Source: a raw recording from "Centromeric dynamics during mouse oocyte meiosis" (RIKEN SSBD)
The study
A collection of confocal time-lapses of living mouse oocytes in meiosis, made to follow SUMO, PIAS ligases, Sgo2 and PP2A at centromeres, and centromeric cohesion.

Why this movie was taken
It is one of several Sgo2 recordings, and was not chosen for what it shows. The oocyte expresses Sgo2-SunTag (green; SunTag is a repeated tag generally used to amplify fluorescence) and H2B-mCherry (magenta, chromosomes). No drug or other treatment is mentioned. Left: fluorescence, a maximum projection of 10 planes 2.5 µm apart, so depth is lost and objects at different heights can overlap. Right: transmitted light, middle plane only. Field 30 µm, 0.085 µm per pixel. 141 frames, about 2.1 min apart, from 0 to 293.9 min; the meiotic stage at the first frame is not recorded. Eight frames are missing and black. Whole-field jumps are probably the microscope re-centring. Images are smoothed, gamma 0.8, with one fixed contrast per channel, so weak green may be mostly background; bleaching is uncorrected.
Question the movie was meant to answer (inferred): where is Sgo2 signal relative to the chromosomes, and do its position and brightness change over time as the chromosomes are followed through meiosis?

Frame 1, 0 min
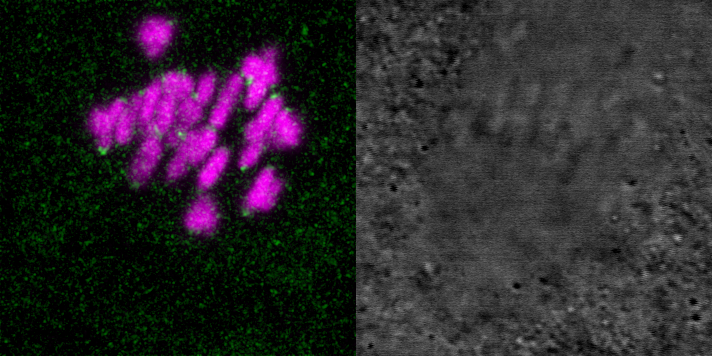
The oocyte appears to be in meiosis I, in metaphase I or late prometaphase: its chromosomes are condensed and gathered on a spindle. In mouse, 20 bivalents form at this stage, each a pair of homologues held together by crossovers and by cohesin along the arms. Separase cleaves arm cohesin at anaphase I, while Sgo2 recruits PP2A to keep centromeric cohesin (Rec8) dephosphorylated and resistant, so sister chromatids stay together until meiosis II. The recording can test whether Sgo2 stays at centromeres through this sequence.

H2B-mCherry shows elongated bodies, about 4 µm long, many with parallel long axes, as expected if microtubules pull homologous kinetochores toward opposite poles. They form a broad, loose band, with a few rounder bodies outside it on both sides. These could be bivalents that have not yet congressed, or rim members of a plate seen obliquely in the projection; one frame cannot tell. The granule-poor cytoplasm around them in transmitted light fits a spindle excluding organelles, although no spindle marker is present.

Sgo2-SunTag forms small foci, several at chromosome tips, where the near-terminal centromeres of mouse chromosomes should lie in stretched bivalents. Other foci overlap chromosome bodies, perhaps only through projection. Many tips lack a clear focus, but the signal is too close to background to say that Sgo2 is absent there.

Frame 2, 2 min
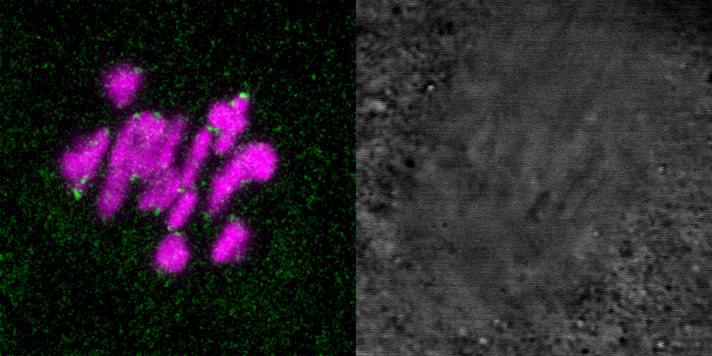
The oocyte holds its bivalents on the spindle, and no homologues have separated. Most of the whole-group displacement is shared by all the chromosomes and says nothing about the spindle. Against that common shift, individual bivalents have moved by only about 1 µm or less: the outlier on one side of the band sits slightly closer to it, while one on the opposite side sits slightly farther away. Such small, uncoordinated moves would fit kinetochores still adjusting their microtubule attachments, at metaphase I as well as before it; one interval cannot establish a direction, and tilting or overlap in the projection could contribute. No congression can be claimed.

Sgo2-SunTag foci are again at chromosome tips. A slender bivalent in the middle of the band has signal at or near both ends, as expected for homologous centromeres pulled toward opposite poles, although foci at touching tips could belong to the neighbour. This strengthens the centromeric reading. Foci differ in which ones are visible from frame to frame, so no gain or loss of Sgo2 can be claimed.

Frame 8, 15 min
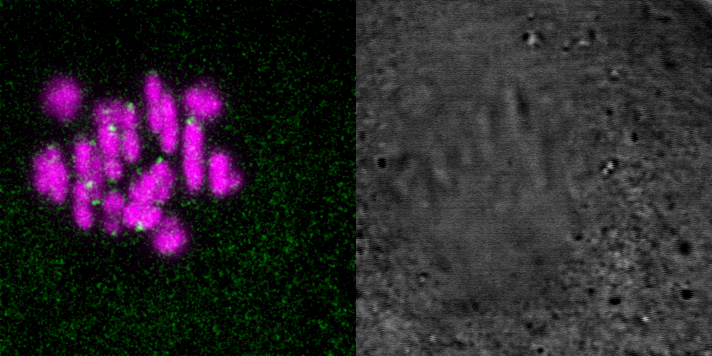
The spindle, or the whole oocyte carrying it, turned by roughly 30° without any homologues separating. The bivalents' long axes swung together in successive steps, and the peripheral chromosomes swept round with them, keeping nearly the same places relative to the group. That coherence suggests the chromosomes are held by one mechanical framework, probably the spindle microtubules. The transmitted light cannot tell rotation of the spindle from rotation of the cell.

None of the peripheral bivalents clearly congressed, although the slender ones shifted and became easier to resolve. This favours an obliquely viewed plate or ring of bivalents, so metaphase I, over stragglers still on their way to the equator.

Sgo2-SunTag foci stayed at several tips through the turn, including one end of a slender bivalent, as expected for stably centromeric Sgo2. One focus briefly looked very bright around 10 min, then faded; overlapping centromeres could explain this without recruitment or loss.

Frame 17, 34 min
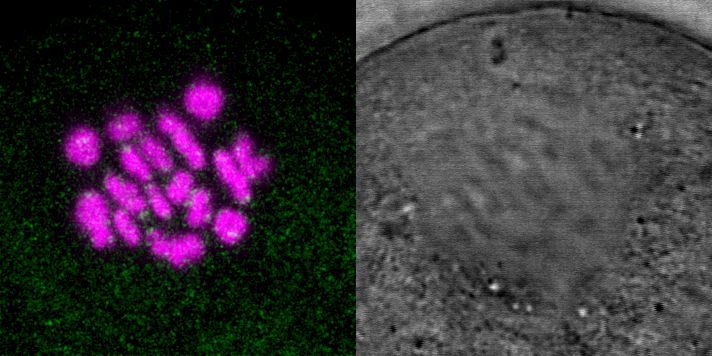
The oocyte is still in meiosis I, with its bivalents joined, while the spindle probably tips within the cell. The bivalents turned another 30° or so together, and many now project shorter and rounder, spread like tiles in a disc. Synchronous shortening fits stretched bivalents tilting toward the viewing axis better than each losing tension. It strengthens the oblique-plate reading over stragglers: the round peripheral bodies may be rim bivalents seen end-on. The thick central body resolved into two while its neighbours stayed intact, so this was probably overlap clearing rather than anaphase.

The chromosomes also came closer to the cortex, mostly between about 21 and 27 min. Actin-driven spindle migration does this in mouse oocytes before polar body extrusion, but cell rolling or a changed transmitted-light plane could too.

Sgo2-SunTag foci stayed at several tips through 27 min and are harder to find by 34 min. Tilting behind chromatin, or bleaching, could explain this without Sgo2 loss.

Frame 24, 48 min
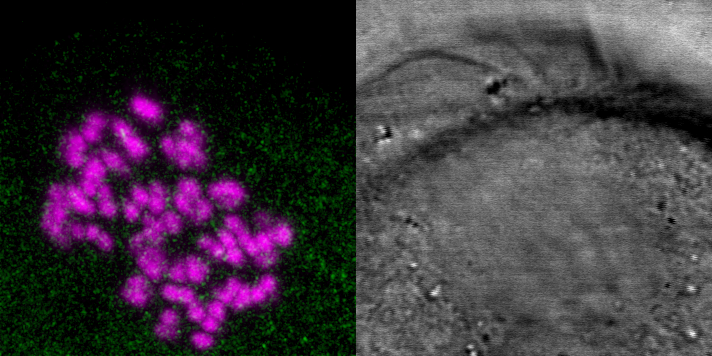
The oocyte has entered anaphase I. Bivalents are still intact at 40 min, but by 44 min the chromatin has broken into more, smaller bodies. By 48 min these spread into two overlapping groups, displaced roughly along the bivalents' former long axis, as expected for separating homologues seen obliquely. APC/C-Cdc20 probably destroyed securin and cyclin B1, freeing separase to cleave arm cohesin across all bivalents nearly together. The peripheral bodies show no obvious delay, which fits a complete metaphase I plate rather than one with stragglers.

Sgo2-SunTag foci were clear again at bivalent tips at 36 and 38 min, so the dimming at 34 min was not loss. They weaken as the homologues part: about 30 detectable foci at 36-38 min fall to about 10 at 44 min and 6 at 48 min. The cytoplasmic signal does not fall meanwhile, so bleaching is unlikely to be the cause and Sgo2 is probably leaving centromeres, though movement and overlap add to the decline. In other mouse oocyte studies, pericentromeric Rec8 survives anaphase I (PMC8629431).

The cell edge changes abruptly at 48 min, but nothing identifies it as a polar body.

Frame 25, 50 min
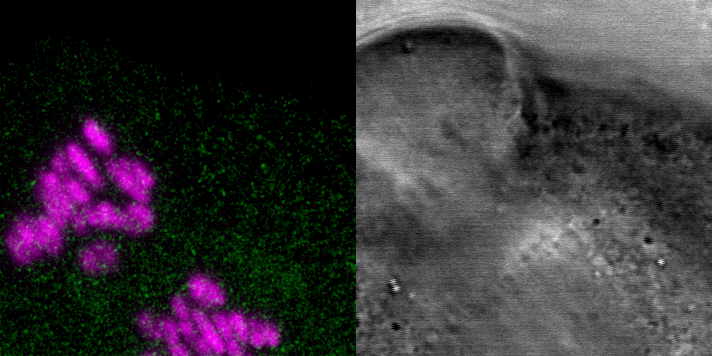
The oocyte is now well into anaphase I and has begun to form its first polar body. The two overlapping chromosome groups have become two compact sets with about 5 µm of chromatin-free cytoplasm between them, confirming that homologues are segregating. Spindle elongation probably adds to kinetochore pulling here, but such a large gap in 2 min may also reflect the spindle tipping into the image plane.

The outer set lies in or just beneath a smooth, granule-poor cortical bulge with a sharp shoulder, most likely the extruding polar body. The arched edge at 48 min may therefore have been part of this bulge after all. No complete furrow divides the two sets. One dim, round body trails the outer set; it could be lagging or merely at another depth.

Sgo2-SunTag shows no convincing tip foci in either set, completing the decline seen since 44 min. The cytoplasmic signal has not dimmed, so bleaching does not explain this; Sgo2-SunTag has probably left the centromeres, although weak foci blurred by fast movement cannot be excluded. The inner set is cropped, so chromosomes cannot be counted.

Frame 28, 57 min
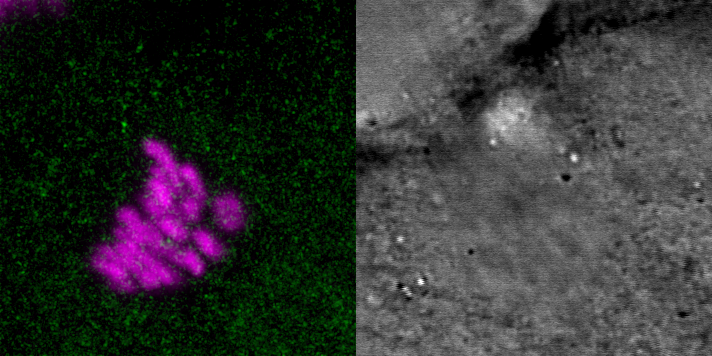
The oocyte is finishing anaphase I and starting cytokinesis around its first polar body. The gap between the two chromosome sets widens from about 5 µm at 50 min to 8 µm at 52, 11 µm at 55 and 13 µm at 57 min, a fairly steady 1-1.5 µm per minute. This fits anaphase B, in which sliding antiparallel microtubules lengthen the central spindle, although part of the early gain could be the spindle tipping into the plane.

Granular cytoplasm and cortex now close in from both sides of the bulge, leaving a neck between the sets by 57 min, so a cytokinetic furrow, presumably an actomyosin ring, is ingressing around the spindle midzone. Sealing is not visible. The dim body behind the outer set lay against its neighbours by 52 min, so persistent lagging is unlikely.

The retained set is now in full view as a tight wedge of rods roughly along the spindle axis, probably dyads; sister chromatids are not resolved. Sgo2-SunTag still shows no convincing centromeric foci there.

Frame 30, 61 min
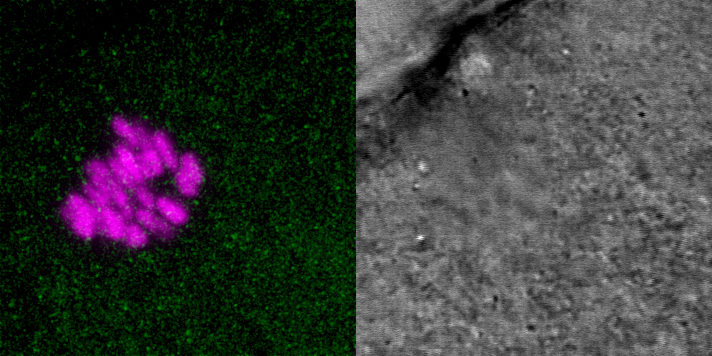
The oocyte is closing off its first polar body while the chromosomes it keeps stay condensed. The dark boundary between bulge and oocyte was interrupted at the neck at 57 min and runs almost unbroken by 61 min, so the furrow has probably ingressed most of the way. A bright patch just inside it shrinks, perhaps as the central spindle is squeezed. One transmitted-light plane cannot show sealing, and the polar body's chromosomes have left the field.

Most of the retained set's displacement is shared with the cell edge, so it is not spindle movement. Within the set, the dyads draw closer along its longer dimension, and the dim, round outlier becomes a brighter oval beside its neighbours, probably by turning or changing depth. The rods remain distinct, with no sign of decondensation; mouse oocytes normally go from meiosis I to II without an interphase.

Sgo2-SunTag shows no convincing centromeric foci; the scattered specks on chromatin resemble background.

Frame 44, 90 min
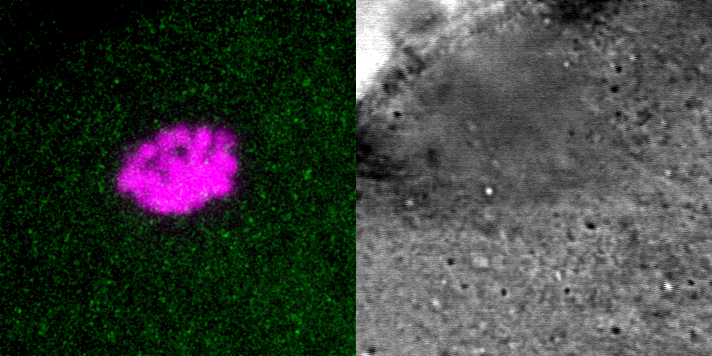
The oocyte has probably passed through telophase I toward meiosis II, with its retained chromosomes gathered into one mass. H2B-mCherry shows the set shrinking from about 12 by 11 µm to 11 by 8 µm, mostly by 71 min, while separate rods merge and brighten. Loss of spindle tension and active chromosome clustering could both contribute; turning of the group would also increase overlap. Lobes and a small gap remain at 90 min, without a smooth, round nucleus, so extensive decondensation is unlikely.

A granule-poor zone now extends from the chromosomes to the cortex, probably occupied by remaining spindle microtubules that exclude organelles. The boundary beside the polar body looks interrupted again at 65 min and is more continuous by 86-90 min, so 61 min was weak evidence for near-closure.

Sgo2-SunTag forms no centromeric foci. The reporter itself is still there: its cytoplasmic signal rises between 61 and 90 min, and the chromatin is no brighter than the cytoplasm around it. Bleaching or lack of reporter therefore does not explain the empty centromeres; Sgo2-SunTag is probably not bound there at a detectable level between the divisions. In mouse spermatocytes, Sgo2 likewise leaves centromeres at the end of meiosis I and reloads before the second division (PMC2652116), but in oocytes the native protein was reported beside kinetochores through telophase I (PMC8629431).

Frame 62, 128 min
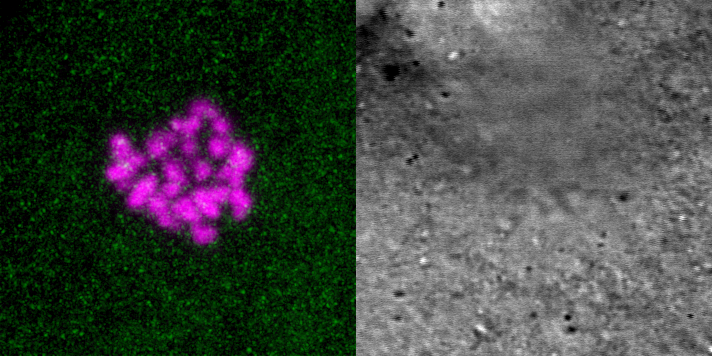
The oocyte has probably entered prometaphase II: its clustered chromosomes disperse while staying condensed, as expected when a new spindle begins to capture and move dyads. H2B-mCherry shows the mass opening from about 10 by 7.5 µm to 12 by 12 µm. Spreading is gradual until about 115 min, then chromosomes separate clearly by 122–128 min. The short, distinct bodies that emerge support the earlier view that they never decondensed extensively, although turning of the group may also reduce overlap.

A rod projects from the cluster into the granule-poor zone at 103–109 min and is no longer distinct by 115 min. Microtubules or a motor may have pulled one dyad, but tilting could look similar. No plate has formed. Sister separation cannot be judged at this resolution.

Sgo2-SunTag specks appear on several chromosomes by 128 min, perhaps Sgo2 returning to centromeres, where other studies find it in meiosis II. They remain close to background, so this is tentative.

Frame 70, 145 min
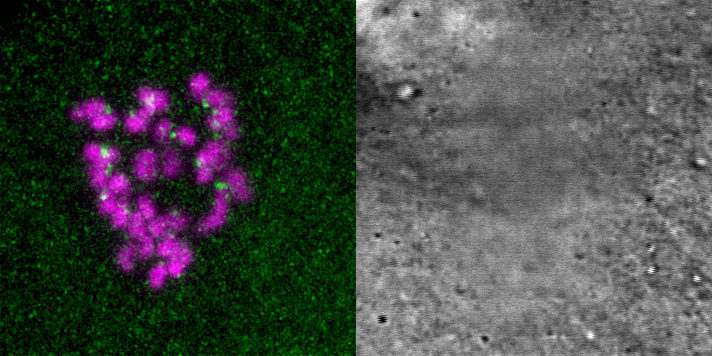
The oocyte is in prometaphase II, and its still-condensed chromosomes are being spread apart, probably by microtubules of the growing second spindle. H2B-mCherry shows the group widening from about 12 by 12 µm to 14 by 14 µm by 136 min, then to about 15 by 18 µm by 145 min. Most bodies now lie around a sparsely occupied interior, as if arranged over the surface of a microtubule mass, although a few project centrally. No plate or two-group separation appears, so this is not anaphase II.

Sgo2-SunTag foci become distinct from 130 min and are plain on several chromosomes at 134–145 min, at their edges or between paired bodies. This strengthens the tentative return: uncorrected bleaching cannot brighten foci, though spreading may unmask some. A focus between two bodies could mark the centromere joining splayed sister chromatids, but neighbouring dyads could look alike. Sgo2 there would fit PP2A recruitment and continued Rec8 protection, neither visible here.

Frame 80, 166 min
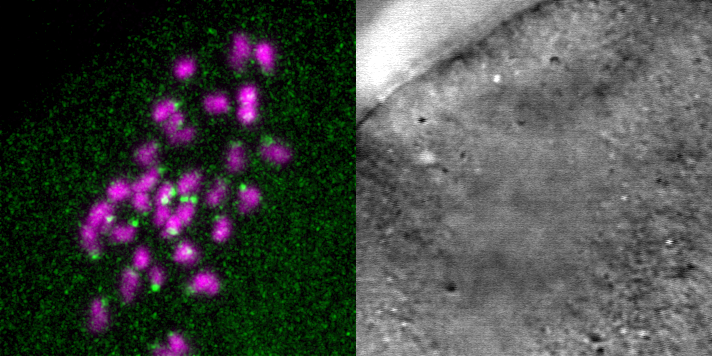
The oocyte is scattering its condensed chromosomes along a lengthening granule-poor zone, presumably the growing second spindle, instead of aligning them. H2B-mCherry shows the group stretching along one axis from about 18 to 28 µm, mostly by 155 min, and then running out of the field, while its width stays near 14-18 µm. Bodies remain between the ends, so this is not an ordinary anaphase II.

Roughly 30 or more bodies are distinguishable by 166 min, whereas 20 dyads are expected; splayed arms of intact dyads inflate such a count. The isolated small ovals are more telling: at 166 min about six carry only 2-3% of the set's H2B signal each, where an average dyad should carry 5% and only the very smallest less than 3%. Isolated whole bivalents in meiosis I carried about 6%. Some sister chromatids have therefore probably come apart early, although chromosomes at the edge of the imaged depth would also look light. Single chromatids cannot bi-orient stably, which would explain the scatter.

Sgo2-SunTag foci are bright, often one at a body's tip or edge, as expected for near-terminal centromeres. Two adjacent foci in a gap between bodies at 166 min could be sister centromeres. If sisters have separated, Sgo2 persists without cohesion, so the protection inferred at 145 min is now less secure.

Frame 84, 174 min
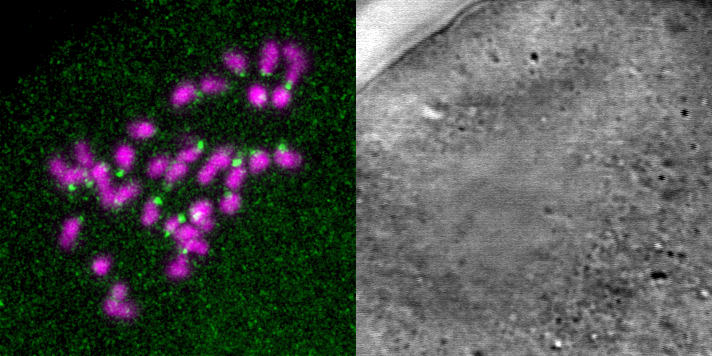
The oocyte keeps its chromosomes scattered in a probable prometaphase II, but gathers some of them partway: many now form a loose band across the middle of the granule-poor zone, with smaller groups left on both sides. The band appears by 168 min, while elongation largely stops; the group spans roughly 27-32 µm and fits in the field by 174 min. This would fit partial congression on a spindle holding some chromosomes near its ends, although turning in the projection could also sharpen the band.

The case for early sister separation becomes stronger in the upper group. Two equal bodies, joined end to end since at least 164 min and moving as one, come apart between 172 and 174 min, with centres about 2 µm apart. Each carries about 3% of the set's H2B, so together they fit a large dyad losing its centromeric cohesion. Unrelated neighbours held together by chance remain possible, but less likely after moving as a unit for 8 min.

Sgo2-SunTag foci persist, mostly at one tip or edge. Several outlying chromosomes carry theirs on the side facing the group, as expected if kinetochores face spindle microtubules and arms point outward. The two parting bodies still carry signal at or beside their inner ends. Sgo2 presence therefore cannot by itself show that cohesion is intact.

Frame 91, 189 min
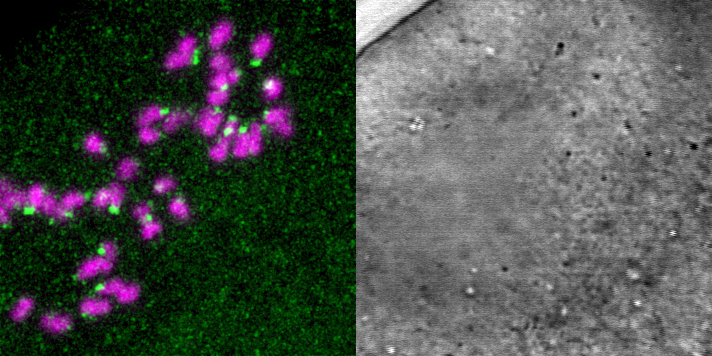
The oocyte fails to hold the partial alignment of 174 min: its loose band survives to about 181 min, then comes apart, so that reading of congression should be downgraded to a transient arrangement. By 185-189 min, chromosomes from one end of the band have joined the group nearest the cortex, while the other end has drawn into a chain running out of the field. Several bodies still lie between. This piecemeal regrouping, rather than one synchronous split, argues against ordinary anaphase II. Single chromatids captured from only one side, or a spindle that is bending or poorly focused, could produce it; spindle turning probably contributes to the changed pattern.

Sgo2-SunTag foci remain bright at tips or edges, including on isolated bodies, so Sgo2 stays at centromeres as chromosomes scatter. In the cortical group, now partly a ring by projection, several foci face inward, as expected if kinetochores contact shared microtubules. The two bodies that parted at 174 min stay apart and move on separately, about 3.5 µm between centres at 178 min and 4.5 µm at 181 min. That persistence strengthens the reading of separated sisters, although neighbours parting by chance cannot be ruled out.

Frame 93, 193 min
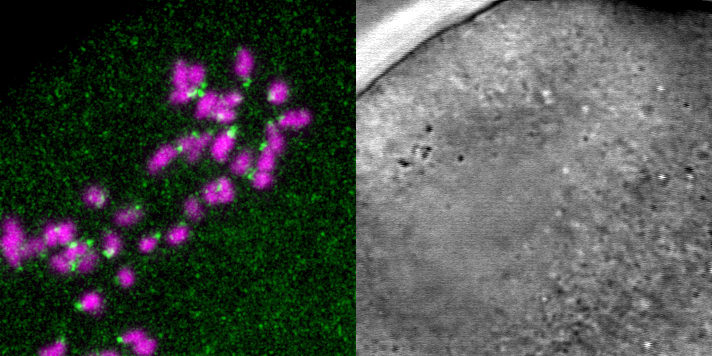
The oocyte keeps rearranging its chromosomes without aligning or segregating them, so it is still probably in a disordered prometaphase II. The group nearest the cortex loses the open, ring-like outline of 189 min and becomes several loose clusters. That outline was therefore a passing arrangement or projection, not a stable structure. A string of mostly single bodies now links it to the chain at the other end, with no two sets moving apart. Much of the displacement is shared with the cell edge, but unequal shifts within the group suggest local microtubule pulling, or the spindle turning in projection.

Sgo2-SunTag foci remain at tips and edges. In the cortical group, foci from adjoining bodies now meet at one point, and a nearby single chromosome still faces its focus inward, which again fits kinetochores sharing microtubules. One two-lobed body carries Sgo2 in its cleft, possibly a dyad still joined at its centromere, though overlapping neighbours could look alike. Sister separation may therefore be incomplete.

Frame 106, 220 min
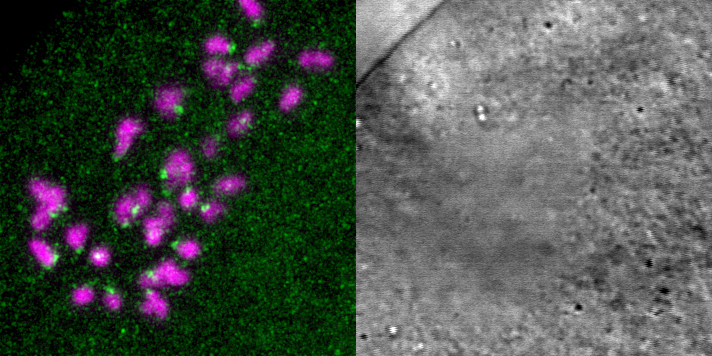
The oocyte still builds neither a plate nor two separating sets; its chromosomes keep regrouping, so the disordered prometaphase II persists. H2B-mCherry shows a row of bodies by 197 min that breaks up by about 206 min, and gaps at 206-212 min that fill again by 216-220 min, when bodies lie scattered over about 30 µm. Such reversals argue against delayed anaphase II and fit chromosomes repeatedly gaining and losing microtubule attachments, though spindle turning must also reshuffle the projection.

With most of the set back in view, about as many bodies are distinguishable as at 174 min, so there is no sign of sisters rejoining. Several isolated ones still carry only 2-3% of the H2B signal, as expected for single chromatids. Separation may be partial, however: what is probably the same two-lobed body carries Sgo2-SunTag between its lobes at 216 and 220 min, as expected for a dyad joined at its centromere.

Other foci remain at tips or edges, several facing inward on peripheral chromosomes. Sgo2 therefore stays centromeric, without securing alignment.

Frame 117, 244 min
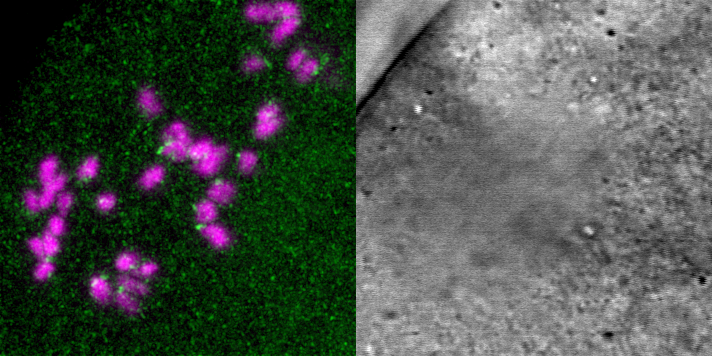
The oocyte still keeps its chromosomes condensed and unaligned, so M-phase persists without an orderly metaphase II. H2B-mCherry shows the half nearer one end of the granule-poor zone opening into a rough ring around a sparse interior by 229-235 min. By 244 min this ring has become a column, a compact clump and a central chain, with a few single bodies between, while another group reaches the field edge. These unequal groups are not two segregating sets. Attachment to several poorly focused microtubule arrays or poles could produce them, although no spindle marker tests this and turning could alter the outline.

During the ring phase, several rim chromosomes carry Sgo2-SunTag on their inward side, again fitting kinetochores facing shared microtubules with arms outward. At 239 min, an end-to-end pair has one focus in its gap and another at an outer tip, so it need not be a dyad joined at a single centromere. Foci look fainter at 244 min, but one frame cannot separate Sgo2 loss from depth, overlap or bleaching.

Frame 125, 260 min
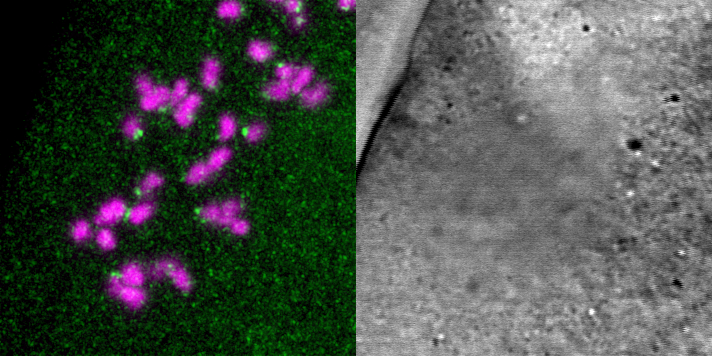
The oocyte goes on reshuffling its condensed chromosomes without forming a plate or two segregating sets, so the disordered M-phase persists beyond 260 min. H2B-mCherry shows the column and clump of 244 min breaking up by 250 min, short chains at 250-254 min, and then small clusters and single bodies by 258-260 min. The group still spans the field, with some bodies cut off, and roughly 30 remain distinguishable. Each arrangement lasts only minutes, as expected if unstable attachments let microtubules repeatedly capture and release chromosomes; turning of the spindle or cell contributes, since the cell edge also tilts.

Sgo2-SunTag foci are distinct again from 246 min, so the faintness at 244 min was not lasting loss. At 260 min, chromosomes on opposite margins carry their focus on the side facing the group's interior, strengthening the view that kinetochores face shared microtubules. Another focus lies between two bodies, perhaps joined sisters, but neighbours brought together could look alike. Sgo2 thus stays centromeric while alignment fails.

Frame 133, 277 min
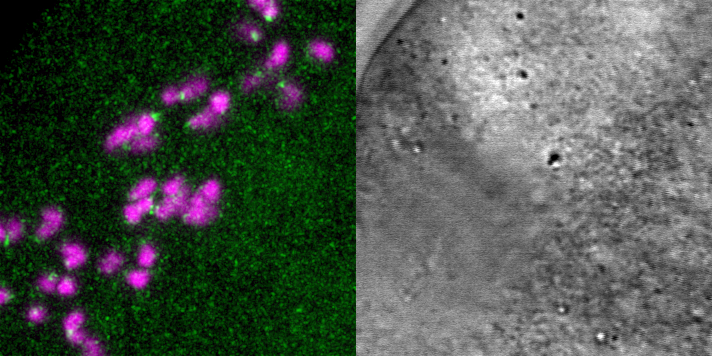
The oocyte goes on redistributing its condensed chromosomes, now concentrating some of them locally without forming a plate that holds the whole set. H2B-mCherry shows many single bodies and small ring-like clusters at 262-267 min. From 269 min several central bodies draw together, and by 277 min they form a compact row about 8 by 4 µm, with long axes partly parallel. A gap of a few µm separates this row from the clusters nearer the visible cortex, while others lie scattered at the opposite end and run out of the field. Three or more unequal groups are not two segregating sets. Microtubules may be bundling neighbouring kinetochores or briefly balancing a few chromosomes, but the row is only minutes old, and turning could also bring bodies into line.

Sgo2-SunTag foci persist. Some sit where adjoining bodies meet, at 267 min and within the row at 277 min. These could be joined sister centromeres or neighbours sharing microtubules, so Sgo2 position still does not show whether cohesion is intact.

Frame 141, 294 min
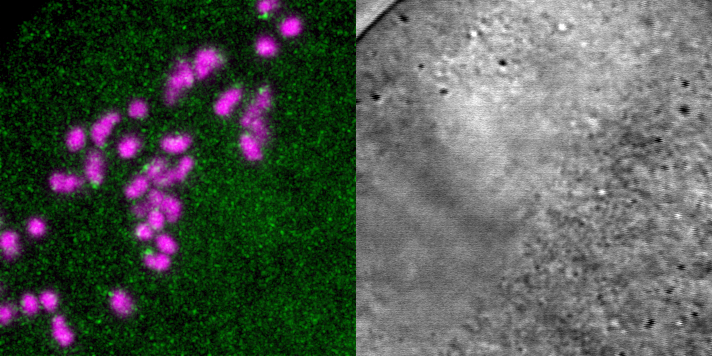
The oocyte ends the recording condensed and still unaligned. H2B-mCherry shows the compact row of 277 min splitting by 279 min and loosening by 283 min, so it was not the start of a lasting plate. By 288 min the central chromosomes form a steep column about 11 µm long, still present at 294 min, while others stay scattered toward both ends. Microtubules may be gathering them around a local axis, although turning also changes the outline. Many small single bodies remain, still fitting partial early sister separation without proving it.

Sgo2-SunTag foci vary between frames but persist: one lies between two bodies at 279 min, others sit at tips at 292 min, and a few are clear at 294 min. Beneath this variation they have faded slowly, the brightest by about 40% since 166-185 min, while the cytoplasmic signal kept rising; bleaching of bound reporter, slow release or poorer focus could each contribute. Across the movie, Sgo2-SunTag marked centromeres in meiosis I, left them as homologues parted, and returned from about 130 min. Its return did not ensure alignment. Disturbed cohesion or attachment, reporter expression or imaging stress could explain that; no control separates them here.

